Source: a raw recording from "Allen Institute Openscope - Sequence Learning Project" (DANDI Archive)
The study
Head-fixed mice on a running wheel passively watch three 2 s natural movie clips (A, B, C). Four visual cortical areas are imaged at two depths each, before, during and after training on the fixed order A-B-C, to test whether neurons come to predict a learned sequence.

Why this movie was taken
One of many recordings, not chosen for its content; it may be uneventful. Awake male mouse 686381 (137 days, Cux2-CreERT2;Camk2a-tTA;Ai93), after three training sessions, 55 min into a random-order session. Area LM, 269 µm deep. GCaMP6f in upper-layer excitatory neurons brightens when a cell fires. Left: fluorescence, fixed contrast. Right: dF/F against each pixel's clip median, black 0% to white +35%; decreases are not shown, flickering speckle is noise. 142 frames, about 0.42 s apart (4 raw frames averaged), 59.33 s; 1.17 µm pixels. Motion-corrected by the authors, cropped, shrunk, smoothed. Grey screen from 6.8, 10.8, 24.8, 34.8, 42.8, 44.8, 52.8 and 58.8 s, 2 s each; otherwise clips. Running (3 s means): 9-15 s (up to 46 cm/s) and 27-39 s (19-36 cm/s); otherwise about 0-1. Brief events may be blurred by averaging.

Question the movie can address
Which cells, if any, change brightness, when, and does this relate to clips, grey screen or running?

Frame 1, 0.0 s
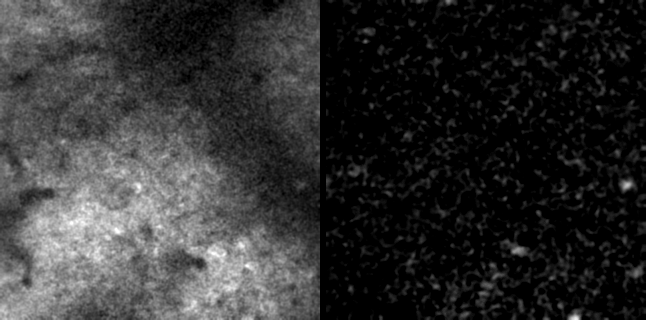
Excitatory neurons in upper-layer cortex of LM, a higher visual area, receive input from primary visual cortex, local neighbours and feedback from other areas. When one fires, calcium enters through voltage-gated channels, binds GCaMP6f and raises its fluorescence within tens of milliseconds; the decay takes several hundred, so each sample here blends several spikes. Running and arousal are known to change the gain of such cells in mouse visual cortex. The experiment asks whether three days of A-B-C training left neurons that anticipate the next clip; random order, with grey gaps, can expose responses that depend on expectation.

A clip is on and the mouse is still. Most of the population is near its baseline: the dF/F view is mainly speckle, with only three compact rises, one beside a dark vessel profile, one in the dim band and one at the lower edge. These are probably somata or thick dendrites with calcium raised by recent firing, though one frame cannot show when it began. A few cells appear as rings because GCaMP is largely kept out of the nucleus, set in a haze of labelled dendrites and axons. Unlabelled blood makes the sharp dark profiles, and the broad dim band is probably the shadow of a surface vessel, so cells there are harder to judge.

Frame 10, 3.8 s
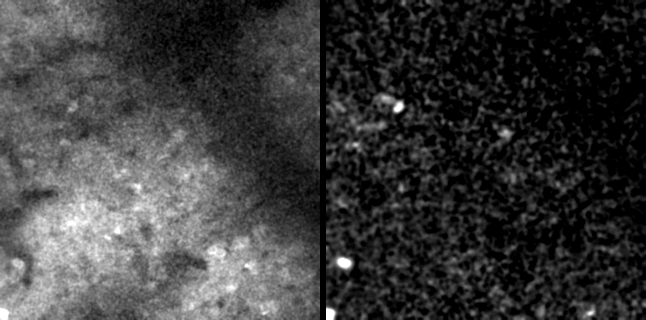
LM is answering the clips with sparse, brief firing that passes from one small set of neurons to another, with no population-wide surge. The cell beside the vessel is still active at 0.8 s and nearly silent by 1.3 s, when a neuron in the middle of the bright tissue flares; it is back near baseline one sample later, which suggests one or a few spikes, since GCaMP6f can fall that fast after a short burst. A thin, oblique element, probably a piece of dendrite, rises at 1.7 s, peaks at 2.1 s and fades by 2.5 s. A neuron in the lower tissue then fires at 2.9-3.4 s. By 3.8 s different cells have risen: one beside the left vessel, one at the corner and one in the upper left.

The mouse is still, so running is not driving this. Clip C starts at 0.8 s and starts again at 2.8 s, yet the same images recruit different cells: the neuron bright 0.5 s into the first showing is silent at that point of the second. Image content alone therefore does not decide which cells fire, so variable responses or spontaneous firing probably contribute. In mouse V1, too, neurons answer natural movies in sparse episodes [PMC8397750].

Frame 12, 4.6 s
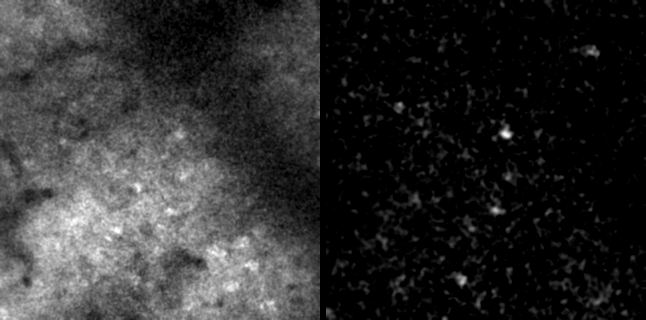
LM's active set turns over again within a single clip, the second showing of C that began at 2.8 s, so these changes follow neither a clip onset nor running. The neuron beside the left vessel is faint by 4.2 s and gone by 4.6 s, and the corner cell is also back near baseline by 4.2 s. A different neuron just right of that vessel brightens only at 4.2 s, while the upper-left cell stays bright through 4.2 s before fading, which suggests it fired longer. By 4.6 s a cell near the dim band, weakly active before, has strengthened, with fainter rises in one within the dim region and two lower down. Changing image content could drive this, but the first showing of C recruited other cells, so spontaneous firing remains as likely.

The diffuse signal between cells also falls after 3.8 s. It falls even in the vessel shadow, while the outlines of cells and vessels stay as they were, so the tissue did not leave focus. Less shared activity in dendrites and axons, or less stray light from the screen as the images change, could explain it.

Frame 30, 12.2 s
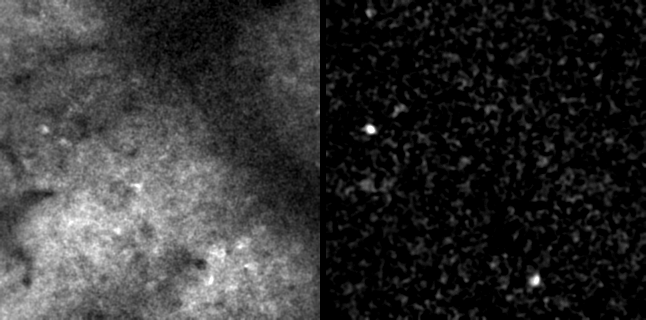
LM's largest group of active neurons so far appears during a grey gap, so these cells do not need a clip on the screen to fire. One very bright upper-left cell is not an example: it starts at 6.3 s, late in clip A, and only carries over into the first gap. At 7.6 s, 0.8 s into grey, another neuron farther to the left flares, and at 8.0 s four more join it within one sample, including the upper-left cell that was fading at 4.6 s. Four of the five are still bright at 8.4 s.

As running begins with a clip on, the field is almost silent at 9.7 s, but one neuron near the upper-left corner and one in the bright tissue flare at 10.1 s. Running onset therefore brings neither a surge nor lasting silence. The left-hand gap neuron then fires again in the second gap, strong by 11.4 s, 0.6 s into grey, and is still bright at 12.2 s alongside a new lower cell. The similar delay, with silence during the clip between, hints at an offset, grey-screen or omission-like response. Both gaps follow clip A, and two cannot exclude spontaneous firing.

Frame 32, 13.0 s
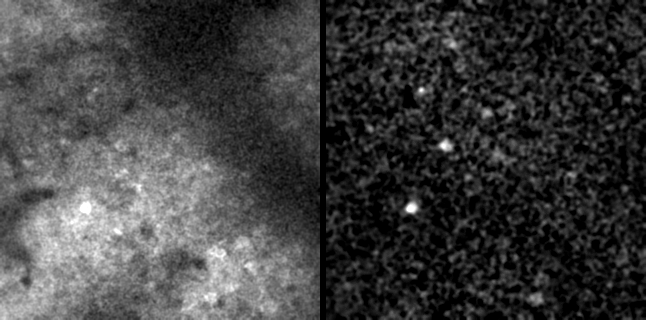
LM swaps its active set as the second gap ends and clip C returns. The two neurons bright in the gap peaked at 11.4-11.8 s and are already decaying at 12.6 s, before the clip begins, so the clip did not switch them off. The lower cell drops almost to baseline within one sample, while the left-hand gap neuron fades more slowly and is nearly gone by 13.0 s.

About 0.2 s after clip onset, a neuron near the left vessel, silent at 12.6 s, becomes the brightest in the field. A second rises in the middle of the tissue, with weaker rises above it. That latency suits a visual onset response. However, neither cell fired at the start of C's two earlier showings, at 0.8 and 2.8 s, so chance firing or a response that depends on the preceding grey is also possible.

The haze between cells rises by several per cent, as strongly in the vessel shadow as in bright tissue, while cell and vessel outlines keep their place despite running. A focus shift is therefore unlikely; shared activity in axons and dendrites, or light from the screen reaching the detector, could each raise it.

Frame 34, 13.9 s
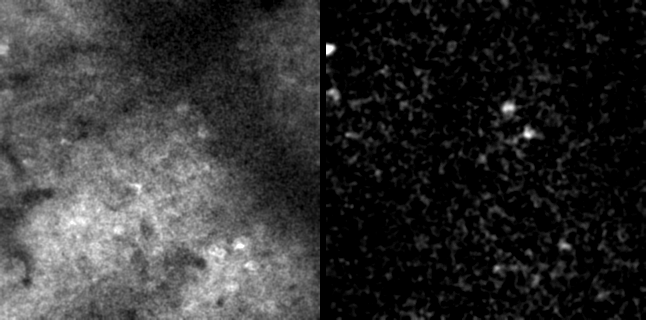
LM keeps replacing its active cells within the first second of this clip, so the onset response, if it was one, is brief and probably gives way to other cells as the images change. The neuron near the left vessel, brightest at 13.0 s, fades at 13.5 s and is gone by 13.9 s, and the mid-tissue cell declines over the same two samples. At 13.5 s an upper-left cell or pair beside the earlier weak spot flares, then disappears by 13.9 s. A cell at the edge of the dim band also rises and stays bright, joined at 13.9 s by another about 40 µm away, and a cell at the left border strengthens. Each follows its own course while cells and vessels stay sharp and in place, so these are probably real firing rather than tissue moving through focus, even though the mouse is running.

The haze between cells drops back across the whole field by 13.9 s with the clip still on. It therefore does not report steady visual drive, but it could follow the changing images, either as shared neurite activity or as screen light.

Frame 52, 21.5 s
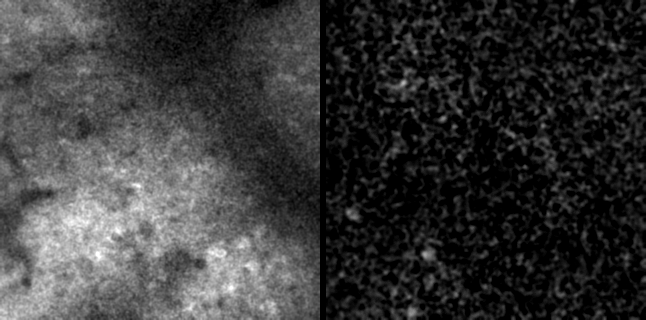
LM becomes quieter while clip A is shown three times in a row, at 14.8, 16.8 and 18.8 s. Just before, at 14.3 s, a thin process about 40 µm long lights up on the upper-left side and fades over two samples, probably a dendrite carrying a calcium signal, and several small elements join at 14.7 s. At 15.1 s, 0.3 s into the first A, one upper-middle neuron flares strongly, while a second, near the left vessels, had already risen at 14.7 s. A third fires in the bright tissue at 16.0 s. The first remains visible at 16.4 s, from slow calcium clearance or further spikes, and the field is almost silent by 17.7 s. A left-side neuron fires at 18.9-19.4 s, weak cells follow at 20.2-20.6 s, and only faint spots remain at 21.5 s.

The strong 15.1 s response does not recur at the same point of the next two A clips, so it is not a reliable response to those images. Adaptation to the repeated clip or lower arousal after running stops could each reduce firing.

The haze rises at 18.9 and 21.0-21.5 s, even in the shadow, with the mouse still and the tissue sharp, so neither running nor focus drift explains it.

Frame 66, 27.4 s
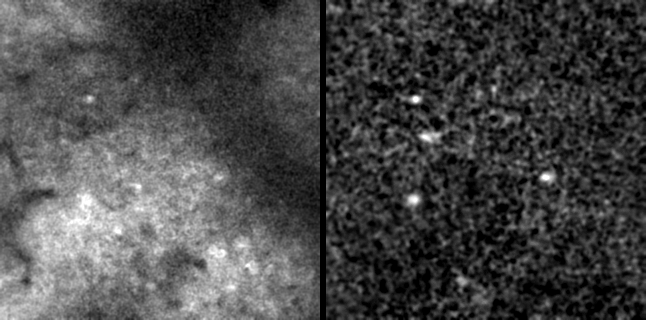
LM fires sparsely through the clips, then recruits several neurons in the third gap. One neuron at the dim-band edge fires from 21.9 to 23.1 s, strongest at 22.7 s, so its activity spans the end of clip C and the change to B, then decays by 23.6 s. A different neuron, farther down the band edge, fires weakly at 24.0-24.4 s. Little else is active at 25.2 s, 0.4 s into grey, so there is no fast offset response.

From 25.7 s, 0.9 s into grey, a corner cell and a pair of bodies near the dim band rise, the pair joined by a thin oblique process. At 26.5 s the upper-left neuron that was very bright around 7 s fires again. The left-hand gap neuron of the first two gaps stays silent, so gap firing is not a fixed response to grey. Spontaneous firing, anticipation or arousal rising before the run could explain these cells.

At 27.4 s, 0.6 s after clip B returns and as running begins, the upper-left neuron and one of the pair persist but are weaker. A neuron near the left vessel and an elongated element above it are newly bright, perhaps image-driven. The haze reaches its highest level, equally in the shadow and with the tissue sharp.

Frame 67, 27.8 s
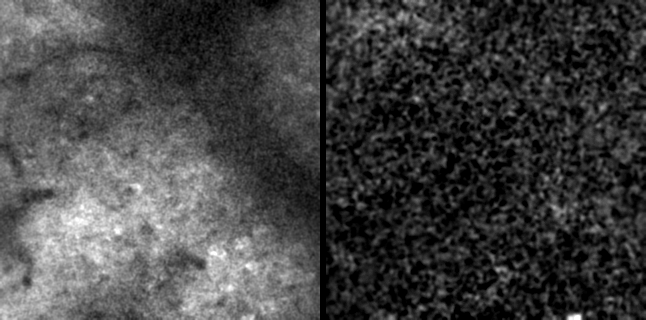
LM goes quiet about 1 s into the clip as calcium from earlier firing clears. The upper-left cell and the dim-band cell had each been falling by about half per sample since 26.9 s and simply continue downward at 27.8 s. The neuron near the left vessel and the elongated element above it, bright for one sample, drop to near baseline together, as expected of GCaMP6f after one or a few spikes. Their shared loss is therefore mostly ordinary decay after bursts that ended at similar times.

Running does not explain it. The fine pattern of cells and vessels changes only slightly during the run, and had already done so by 26.9 s; it does not change further between 27.4 and 27.8 s. The haze stays high, in the shadow as well as in bright tissue.

One cell at the lower edge becomes bright in this sample. It is at the place where a cell was active at 0.0 s, so it is probably the same neuron firing again rather than one carried into view. This plane therefore still shows selective firing, with no surge as running starts.

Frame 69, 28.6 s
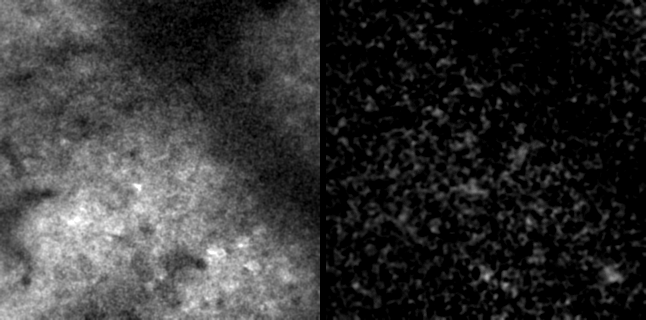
LM still recruits a few neurons late in this clip, so it had not gone silent. At 28.2 s, small elements near the upper-left corner and in the lower left brighten, with a weaker rise in the middle of the tissue. All three are near baseline by 28.6 s, which suits one or a few spikes. The lower-edge cell loses about half its signal with each sample, as expected of calcium clearing after a burst. A broader element toward the lower right stays raised in both samples while its surroundings dim, so it is probably a firing cell, perhaps slightly out of focus.

By 28.6 s the diffuse signal drops widely, even within the vessel shadow, as clip B nears its end. Cell and vessel outlines do not move with it, so a depth shift is unlikely; the images on the screen have changed, which could alter either shared neurite activity or stray light. The individual brightenings therefore remain fair evidence of firing. Running again brings no surge in this plane.

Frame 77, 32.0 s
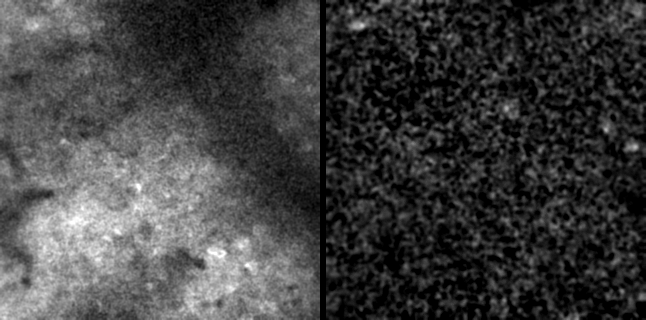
LM keeps firing sparsely through sustained running and a change from clip A to clip B, so neither locomotion nor new images recruits the population in this plane. The lower-right element has almost faded by 29.0 s, as expected for decaying calcium. At 29.5 s a neuron near the dim band and two small elements beyond it flare briefly, and only faint spots remain at 30.3 s. At 30.7 s the left-side cell that fired at 18.9-20.6 s flares to the strongest signal of this interval, is still bright at 31.1 s and has decayed by 31.6 s, as after a short burst. That sample falls on the start of clip B at 30.8 s, so an onset response, late-clip content and spontaneous firing all remain possible.

By 32.0 s a cell near the upper-left corner and weaker spots in and beyond the dim band rise. The haze, low at 30.3 s near the end of A, recovers about 1 s into B, as it did in the previous B, including in the shadow. Running continues throughout and the tissue stays sharp, so this change goes with the clip rather than with movement.

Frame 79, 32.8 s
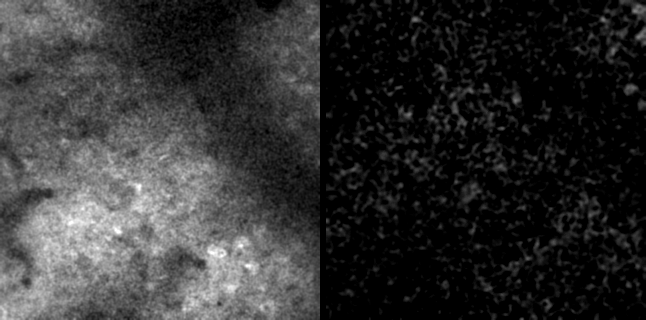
LM shows no strong new firing late in this clip. The cell near the upper-left corner and the spots in and beyond the dim band fade by 32.4 s, the corner cell still faintly raised, so each was probably a brief response. A faint, soma-sized rise in the middle of the bright tissue is present at both 32.4 and 32.8 s while the haze around it falls, so it is probably a weakly active neuron. Small rises at the right margin at 32.8 s are too weak to tell from noise.

The haze drops across the field by 32.8 s, as it did at the end of the previous B clip, although the mouse keeps running and the outlines of cells and vessels are unchanged. A diffuse signal that follows the clip can come from visually driven axons and dendrites, but its fall in the vessel shadow suggests that light from the screen contributes. Clip C begins at about 32.8 s, too close to this sample to judge an onset response.

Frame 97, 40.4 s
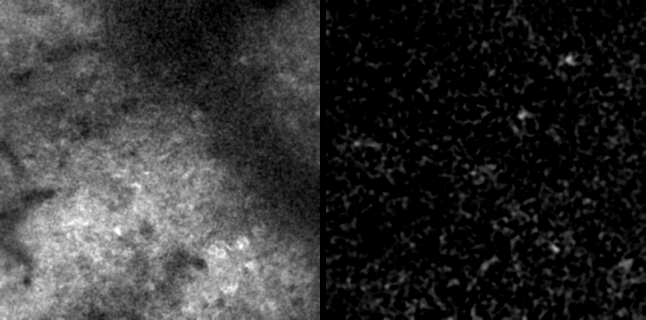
LM's second-gap pair fires again in the fourth gap, this time while the mouse runs. In clip C a neuron at the upper border fires at 33.2 and again at 34.5 s. Just after grey begins, at 34.9 s, a neuron at the dim-band edge and one near the left vessel rise; the first peaks at 35.3 s. The left-hand gap neuron, silent since 13 s, is rising at 35.3 s, 0.5 s into grey, and strong from 35.8 to 36.6 s. The lower-right neuron that accompanied it in the second gap joins at 36.2 s, then a corner cell. Three firings at similar delays, with silence in clips, favour an offset or grey-screen response over chance. The silent third gap followed B, whereas these followed A or C, so the preceding clip may matter.

All are near baseline by 37.9 s, after a single neuron flares at 37.4 s, 0.6 s into B. A neuron beyond the dim band then gives one of the largest transients of the recording, peaking at 39.6 s, 0.8 s into the next B, and fading by 40.4 s as running ends.

The haze is low in grey and higher in the clips around it, while the tissue stays sharp.

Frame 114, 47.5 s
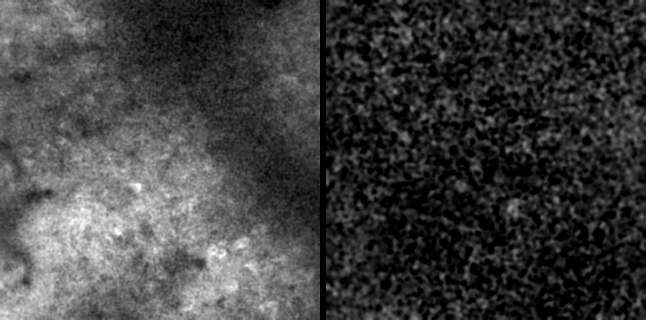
LM repeats one response across clips, then stays selectively active through four seconds of grey with different neurons taking turns. The neuron beyond the dim band fires again at 41.2-41.7 s, peaking 0.9 s into B, close to the 0.8 s of its peak in the previous B. That is a fair sign of a response to particular images, although the B at 36.8 s did not evoke it. A second neuron flares at the band's edge at 41.7 s, and another gives the strongest late burst at 42.1 s; its tail lasts into the gap, with weak renewed activity to 45.0 s.

In grey, a neuron within the band peaks at 44.2 s, an upper-left neuron flares at 44.6-45.0 s, and two upper-left elements at 45.4-46.3 s give way to a mid-tissue cell at 46.7 s. The left-hand gap neuron stays silent, after a clip B and then a second gap, as it did after B in the third gap. This staggered firing resembles spontaneous turnover more than one time-locked omission response.

At 47.5 s, 0.7 s after B returns, strong firing is absent but the haze rises, as early in earlier B clips, with the tissue sharp.

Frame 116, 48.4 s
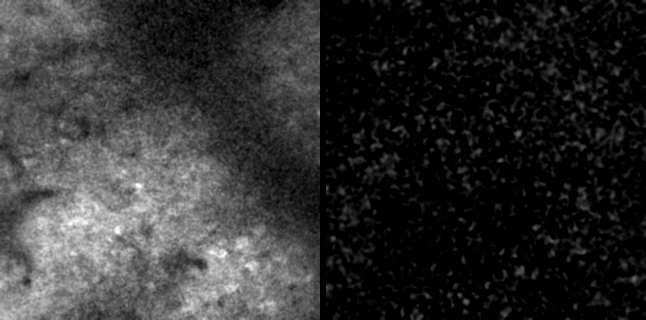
LM stays almost silent through this part of the clip, so a returning movie does not by itself guarantee strong firing in this plane, even after four seconds of grey. The one weak, soma-sized rise, in the bright tissue near the dim band, is fainter at 48.0 s and near baseline by 48.4 s. That suits calcium clearing after a few spikes, and no strong transient replaces it.

The haze falls modestly at 48.0 s, then sharply across the field at 48.4 s, including the shadowed band, with clip B near its end. The mouse is still and the outlines of cells and vessels do not change, so tissue movement is unlikely. The rise about 1 s into B and the fall toward its end repeat the course of the earlier B showings, so the haze follows the clip. Visually driven axons and dendrites could produce this, but its presence in the shadow suggests that screen light contributes. The silence of the somata is therefore not due to loss of focus.

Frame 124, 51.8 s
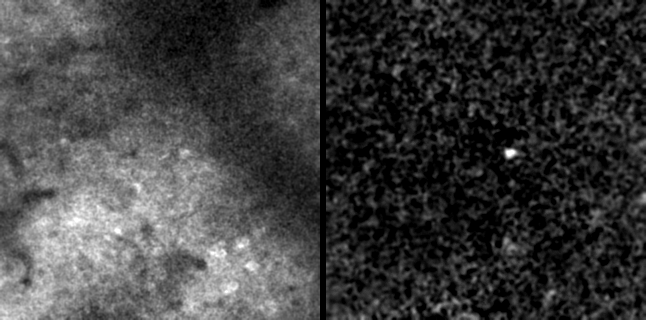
LM breaks its near-silence with two isolated transients, one neuron at a time, so the clips still recruit very few cells in this plane. A neuron in the middle of the bright tissue flares at 48.8 s, with no rise at 48.4 s, and is near baseline by 49.2 s, as expected from a short burst. It is one of the cells that fired together in the first gap, so it can be active with or without a clip. Clip B starts again at about 48.8 s, too close to call this an onset response.

A second neuron, at the dim-band edge, rises at 51.3 s and is strong at 51.8 s, 1.0 s into the next B. The same neuron fired at 41.7 s, 0.9 s into an earlier B, which suits a response to particular images. It missed the B clips between, so the response is unreliable at best and coincidence is not excluded. Only weak rises appear elsewhere, such as a lower-right spot at 50.5 s.

The haze again rises about 1 s into each B, at 49.7 and 51.3-51.8 s, and falls near the end of the first at 50.5 s. The flares do not follow it: the first occurs while it is low, the second while it is high.

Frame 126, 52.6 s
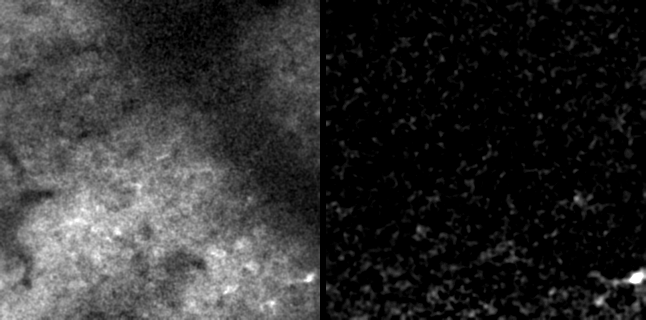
LM's active set turns over once more late in the clip, ending with the strongest signal of this interval just before grey. The dim-band neuron falls to a faint trace by 52.2 s, as expected after a short burst, while a close neighbour and spots at the lower edge and right margin rise, then fade by 52.6 s.

At 52.6 s a compact body near the lower-right corner, absent one sample earlier, becomes very bright together with a thin process running from it. This is probably a soma and dendrite filling with calcium during a burst, as backpropagating spikes can do in pyramidal cells. It comes about 1.8 s after clip B began, so late image content, spontaneous firing or anticipation fits better than an onset response.

The haze collapses meanwhile, as it has near the end of earlier B clips, while the rest of the tissue keeps its outlines. The burst therefore stands out as firing by this cell rather than a body carried into focus.

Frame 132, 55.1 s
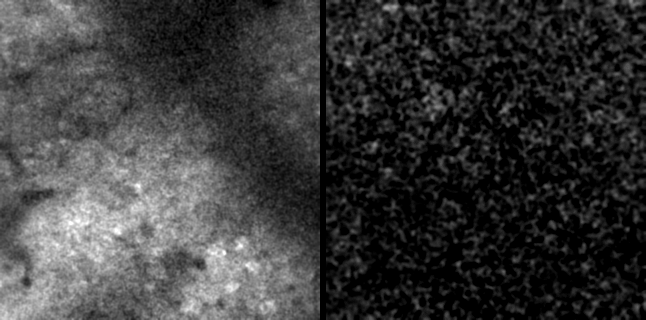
LM carries a few single-cell bursts into the grey gap, then quiets before the clip returns. The lower-right neuron is still bright at 53.0 s, 0.2 s into grey, but its process is already lost. The tissue around it has not shifted, so the thin dendrite probably cleared calcium faster than the soma. The soma then fades by 53.9 s, as expected after a burst that began before the gap.

A neuron at the right margin, briefly active at 52.2 s and silent at 52.6 s, fires more strongly at 53.0 s, and one beyond the dim band peaks at 53.4 s; both are nearly gone by 53.9 s. The first was thus already active during the clip, so only the second could be a purely grey-related response. Another neuron near the left vessel flares alone at 54.3 s, 1.5 s into grey. The left-hand gap neuron stays silent; this gap follows clip B, as the third gap did, when it was also silent.

At 55.1 s, 0.3 s after clip A returns, only diffuse haze rises in the upper field. The onset cells of 13.0 s do not fire, but that onset was of clip C, so this does not test whether they would repeat.

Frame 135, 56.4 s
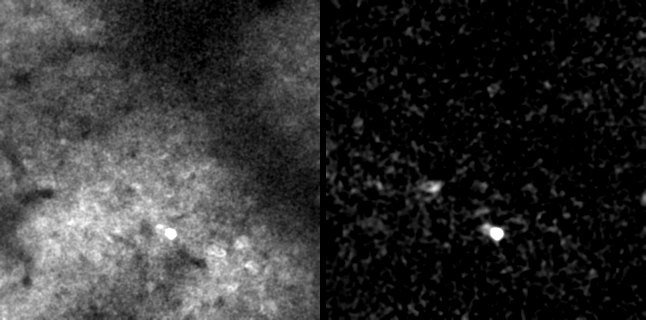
LM answers this clip late and locally: a few neurons fire 0.7 to 1.6 s after it returns, which suits later image content better than clip onset. Spontaneous firing remains possible, but running is not, since the mouse is still. At 55.5 s a right-margin cell, close to the neuron that burst at 52.6 s, and a weak element in the middle tissue rise, and both are gone by 56.0 s. By then an adjacent element and two cells closer to the lower-right group, about 30 µm apart, are bright, along with a spot at the upper-right margin.

One of the two cells falls to a trace by 56.4 s, while the other climbs to one of the brightest signals in the recording, so it probably kept firing and accumulated calcium. The small bright patch attached to it could be a dendrite or a close neighbour.

The haze drops widely at 56.4 s, as clip A approaches its end, while cell and vessel outlines stay in place. The brightest cell rises as the haze falls, so its signal is its own firing and not a change in the background or in focus.

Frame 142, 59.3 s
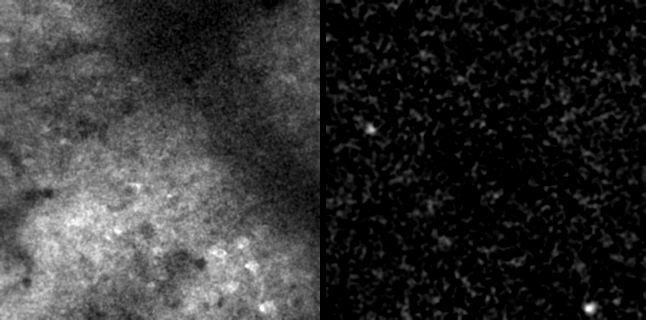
LM ends the minute with single cells firing in turn, no population response to the clip change at 56.8 s, and a possible return of the left-hand gap neuron. The brightest cell from 56.4 s decays over two samples to a trace at 57.2 s, as expected for calcium clearing after a burst, and the mid-tissue element fades with it. About 0.4 s after clip A starts again, only diffuse signal near the dim band rises, and a cell near the left edge fires briefly at 57.6 s.

Late in the clip, at 58.5 s, an upper-left neuron flares, with weaker rises beyond the dim band and in the decayed cell, which may have fired again. All are near baseline by 58.9 s, when a cell at the upper left border is bright; that sample lies close to grey onset, so it need not be an offset response. By 59.3 s, 0.5 s into grey, a lower-right neuron replaces it, and the left-hand gap neuron is rising weakly.

That neuron was rising at the same delay at 35.3 s. It has now been active in four gaps, three after clip A and one after C, and silent in three single gaps or first gaps after B. This favours an offset or omission-like response that depends on the preceding clip, but too few gaps exclude chance or establish sequence prediction.

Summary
Upper-layer excitatory neurons in LM combine visual, local and feedback input; spikes admit calcium, and GCaMP6f then brightens for a fraction of a second or more. Over this minute the population fired sparsely, with single cells or small groups taking turns, usually for one to three samples. Repeats of a clip mostly recruited different cells. Neurons also fired during grey, including five together at 8.0 s, while the field was almost silent during clips at 9.7 and 48.4 s. One left-hand neuron was active only in gaps or decaying from them: strongly from 7.6, 11.4 and 35.8 s, and weakly at 59.3 s. Running brought no surge. A soma and attached process burst at 52.6 s. Diffuse haze rose and fell with the clips while cells and vessels stayed in place, so tissue movement explains little of it.

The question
The movie answers this partly. Individual neurons clearly brighten, and the active set turns over within about a second (3.8-4.6, 13.0-13.9, 52.2-53.4 s). Clips: activity patterns were only slightly more alike between showings of the same clip than of different clips. The best repeats are a neuron peaking 0.8-0.9 s into two successive B clips (39.6, 41.7 s) and another 0.9-1.0 s into two B clips (41.7, 51.8 s), each missing most B clips. Grey: overall firing was not clearly different (about 1.9 active cells per sample against 1.3 in clips, within chance), but the left-hand neuron was locked to gaps, about 0.5-0.8 s after onset. Running: no detectable effect (1.6 active cells per sample running, 1.4 still). Clip order is known, but one random-order minute, without the same cells before training, cannot test sequence prediction.

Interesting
First, the left-hand gap neuron was active in four gaps, three after A and one after C, and silent after B and in the second of two consecutive gaps. It could report the offset of certain images, the grey screen itself, or a missing expected clip. In another task, LM's middle-depth excitatory cells were the exception in responding to image omissions [PMC11787536]. Confidence that it is gap-related is moderate (about 1 in 70 by chance after allowing for all cells), and low for omission. Sorting every gap of the session by preceding clip, before and after training, would test it.

Second, the haze rose about 1 s into B and C but not A. It had nearly the same absolute size in the vessel shadow as in bright tissue, and a similar course with the same clips in other mice and areas. Stray screen light probably contributes most. Neuropil can also follow visual stimuli more reliably than somata [PMC5519560], and in bright tissue an extra rise during C may be that. I am moderately confident; recording with the laser blocked would separate the two.

Third, a process brightened with its soma at 52.6 s but was lost by 53.0 s while the soma stayed bright and the tissue did not shift. It could be a dendrite invaded by backpropagating spikes and clearing calcium faster. Confidence is moderate; faster volumetric imaging with a structural red label would test this.

